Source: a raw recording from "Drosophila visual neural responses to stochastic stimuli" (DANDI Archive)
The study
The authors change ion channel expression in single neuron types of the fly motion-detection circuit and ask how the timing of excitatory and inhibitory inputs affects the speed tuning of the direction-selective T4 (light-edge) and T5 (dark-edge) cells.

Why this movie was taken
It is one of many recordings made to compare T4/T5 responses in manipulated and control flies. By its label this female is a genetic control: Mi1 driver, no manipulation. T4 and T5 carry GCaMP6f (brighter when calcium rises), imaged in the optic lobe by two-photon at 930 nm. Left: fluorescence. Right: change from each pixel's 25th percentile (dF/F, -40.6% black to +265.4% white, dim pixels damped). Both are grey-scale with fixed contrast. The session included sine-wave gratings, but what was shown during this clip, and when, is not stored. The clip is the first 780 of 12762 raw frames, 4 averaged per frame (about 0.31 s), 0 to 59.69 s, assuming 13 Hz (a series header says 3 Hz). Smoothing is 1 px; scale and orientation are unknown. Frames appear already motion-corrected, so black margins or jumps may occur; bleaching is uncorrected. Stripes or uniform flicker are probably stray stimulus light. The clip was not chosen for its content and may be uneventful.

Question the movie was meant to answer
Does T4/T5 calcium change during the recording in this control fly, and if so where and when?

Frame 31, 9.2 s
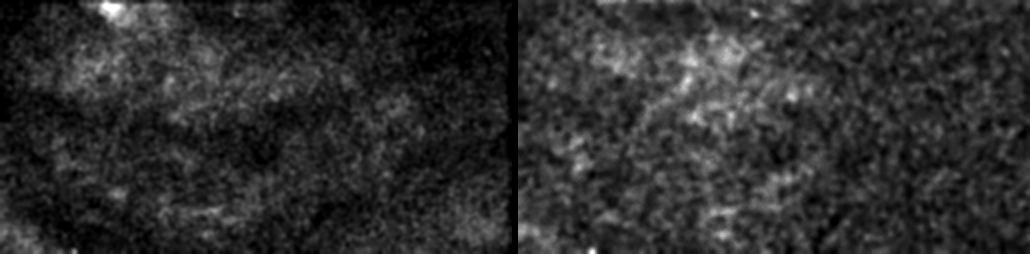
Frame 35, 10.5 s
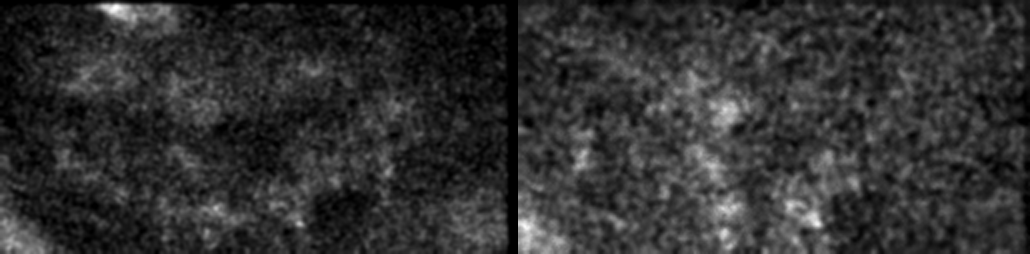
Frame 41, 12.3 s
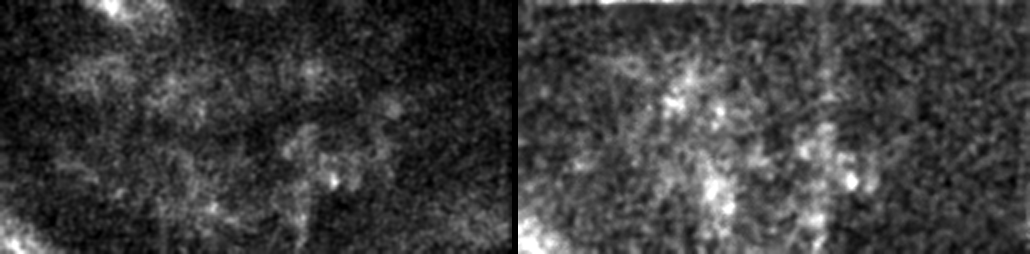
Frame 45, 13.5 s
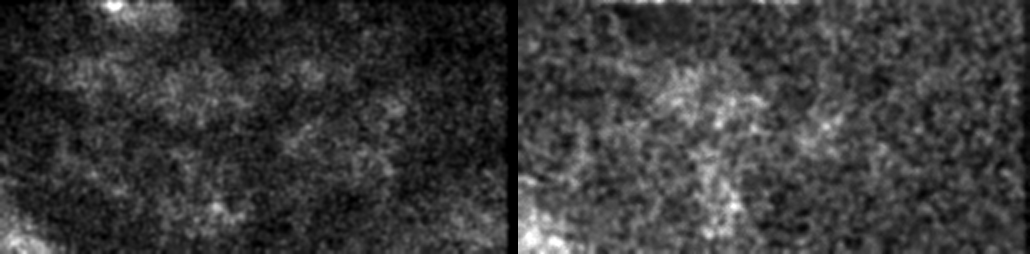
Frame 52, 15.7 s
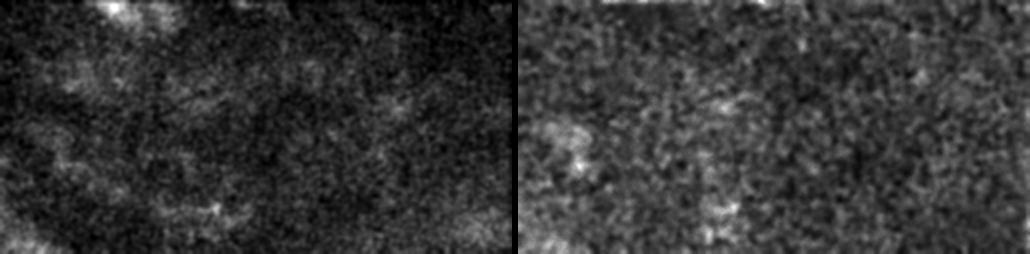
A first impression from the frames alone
One small site holds high calcium for about 15 s per cycle and falls as the dimming sweep passes. Frames: the site is raised at 8.9-24.3 s and again at 33.5-48.0 s, mostly about 140-165% above rest, while the band and cluster sink to a low plateau. It drops within the later sweep of each cycle, at 24.3 s and after 48.0 s, and is near rest in the dark interval. It rises again at 57.8 s. Known: GCaMP6f decay is far too fast to hold this signal, and T4/T5 respond poorly to steady full-field light. Inference: the site may follow local luminance, sustained while its part of the visual field is bright and ended when a dark edge crosses it. It could be an unusually tonic T4 branch, a local response to continuing motion, or an off-target sustained cell with GCaMP. Uniform stray light cannot create the local contrast.

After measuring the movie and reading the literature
One spot stays bright while light lasts
In one control fly, a small spot in tissue labelled for motion-detecting neurons stays bright in the calcium recording for about 15 seconds in each of two apparent light phases and fades as the light dims, more strongly than anywhere else in that fly and unlike anything convincing in five other recordings.

The cause could not be tested: the stimulus log, the other 94% of the recording, other focal planes, the genotype and the source paper were all out of reach. What follows is one strong site in one of six recordings, seen through two complete cycles.

T4 and T5 cells signal moving light and dark edges, usually with brief calcium rises (established knowledge). A patch of about 22 by 31 enlarged pixels on the lower-left strand, indistinguishable from its surround at rest, brightens near 8.6 and 33.8 s, stays up, and fades after about 24.3 and 48.3 s. A third rise starts near 58 s. After removing stray glow it is 141% above rest. Late plateau is 98-109% of early plateau, while cluster, corner and middle band fall to 27-48%.

The first reader's timing and size hold. 'One site' needs narrowing: four weaker regions, mainly in the left band, also hold plateaus at up to 0.57 dF/F against 1.62 here. The end is a fade of about 2 s, not a drop.

No convincing counterpart appears in 0 of 5 other recordings. The site's waveform, inserted at full size, was found again in 42 to 60 of 60 places, so a similar site in the imaged field would usually be seen; weak ones would be missed in three movies, and a few margin pixels there pass the test unexamined. Of 5,414 overlapping response samples, the longest took 6.15 s to halve.

Focus change is unlikely: outside the site, structure is as alike between rest and plateau (0.85-0.94) as between rests (0.80-0.93). Against that, the plateau varies with vertical jitter (r=-0.40), so movement adds something. Continuing local motion on the screen also stays open, because stimulus timing matches the other movies well in only three of five.

I infer that the spot follows local brightness, since it fades close to the time dark-edge responses appear beside it (24.0 and 47.7 s). An off-target sustained neurite (about 43%) is likelier than a tonic T4 branch (about 23%), though the left-band plateaus soften this. The nearest paper I opened, PMC13211874, shows C2, C3 and Mi1 holding calcium plateaus through 5 s of light, so light-held calcium is ordinary in this circuit. What remains new is one flatter, longer case in tissue imaged as T4/T5, of unknown cell type. Neither frame averaging nor the display baseline could create it, though averaging could hide fast repeated events and the durations assume 13 Hz.

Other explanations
1) Tonic T4 branch or subset, about 23%. For: labelled strand, onset with the light-edge burst (8.6 s, as in the cluster), weaker plateaus in the left band. Against: middle band, cluster and corner decay; 0 of 5 other recordings.
2) Continuing local motion or flicker during the plateau, about 14%. For: log missing, and the schedule match with other movies is loose: non-glow field signal correlates only 0.40, 0.28, -0.24, 0.56, 0.48. Against: the trace is flat and other flies' tissue is mostly near rest then.
3) Light-locked focus or position change, about 7%. For: invisible at rest; within the plateau, brightness correlates -0.40 with vertical jitter, so movement adds some variation; structure with the site included correlates only 0.78. Against: with the site masked, left-region structure is as alike between rest and plateau (0.85-0.94) as between rests (0.80-0.93); mean shift is under 0.3 px; a slow change in the right strand (178 to 251 between rests) left the site nearly unchanged (105, 112).
4) Glia or another non-neuronal source, about 5%, untested.
5) Slow indicator decay after one transient, about 3%. Against: flat, then fades with tau ~2 s.
6) Stray light, <1%: 26 units against about 180.
(The remainder, about 5%, is unassigned.)

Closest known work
PMC13211874 (opened), nearest: GCaMP6f calcium in C2, C3 and Mi1 shows a transient then a plateau through 5 s light flashes and returns to baseline at light offset; C2/C3 suppress T4 responses to full-field flashes. Same: light-held plateau ended by dark. Differs: other cell types, 5 s full-field flashes. What is left as new: one flatter, about 15 s site in tissue imaged as T4/T5, cell unknown.
PMC7069908 (opened): review; Mi4, Mi9 and Tm9 do not decay over time, Mi1/Tm3/CT1 do. Inputs, not T4/T5.
PMC8967382 (opened): L1 and L3 carry sustained luminance signals in 10 s flashes, of opposite sign.
PMC8891015 (opened): Mi9 is active in darkness and stops in light; T4 is shunted in the dark. A possible route only; no sustained T4 calcium in the passages read.
PMC8371135 (opened): Tm9 sustained OFF responses, opposite sign.
PMC5582866 (opened), PMC6917495 (opened), PMC10673857 (opened): T4/T5 physiology; no 15 s plateau in the passages read.

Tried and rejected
Glow subtraction: plateau remains. In-plane drift: small. Focus change: structure outside the site does not differ more between states than between rests; not fully excluded from one plane. Saturation: about 0.03% of left-panel pixels. Hidden repeated events: variance within the range of equally bright regions.
Processing: I used the left fluorescence panel, so the 25th-percentile baseline of the change panel cannot create it. Averaging four raw frames (0.31 s) cannot create a 15 s plateau but could merge events faster than about 3 per second. Stored motion correction can leave margin errors; the site is well inside the frame. Single-plane imaging could mix depths. The excerpt is 780 of 12762 frames (6%), so persistence is untested. The 13 Hz rate is assumed; at the header's 3 Hz all durations would be about four times longer.
Searches for a sustained site in T4/T5 found none.

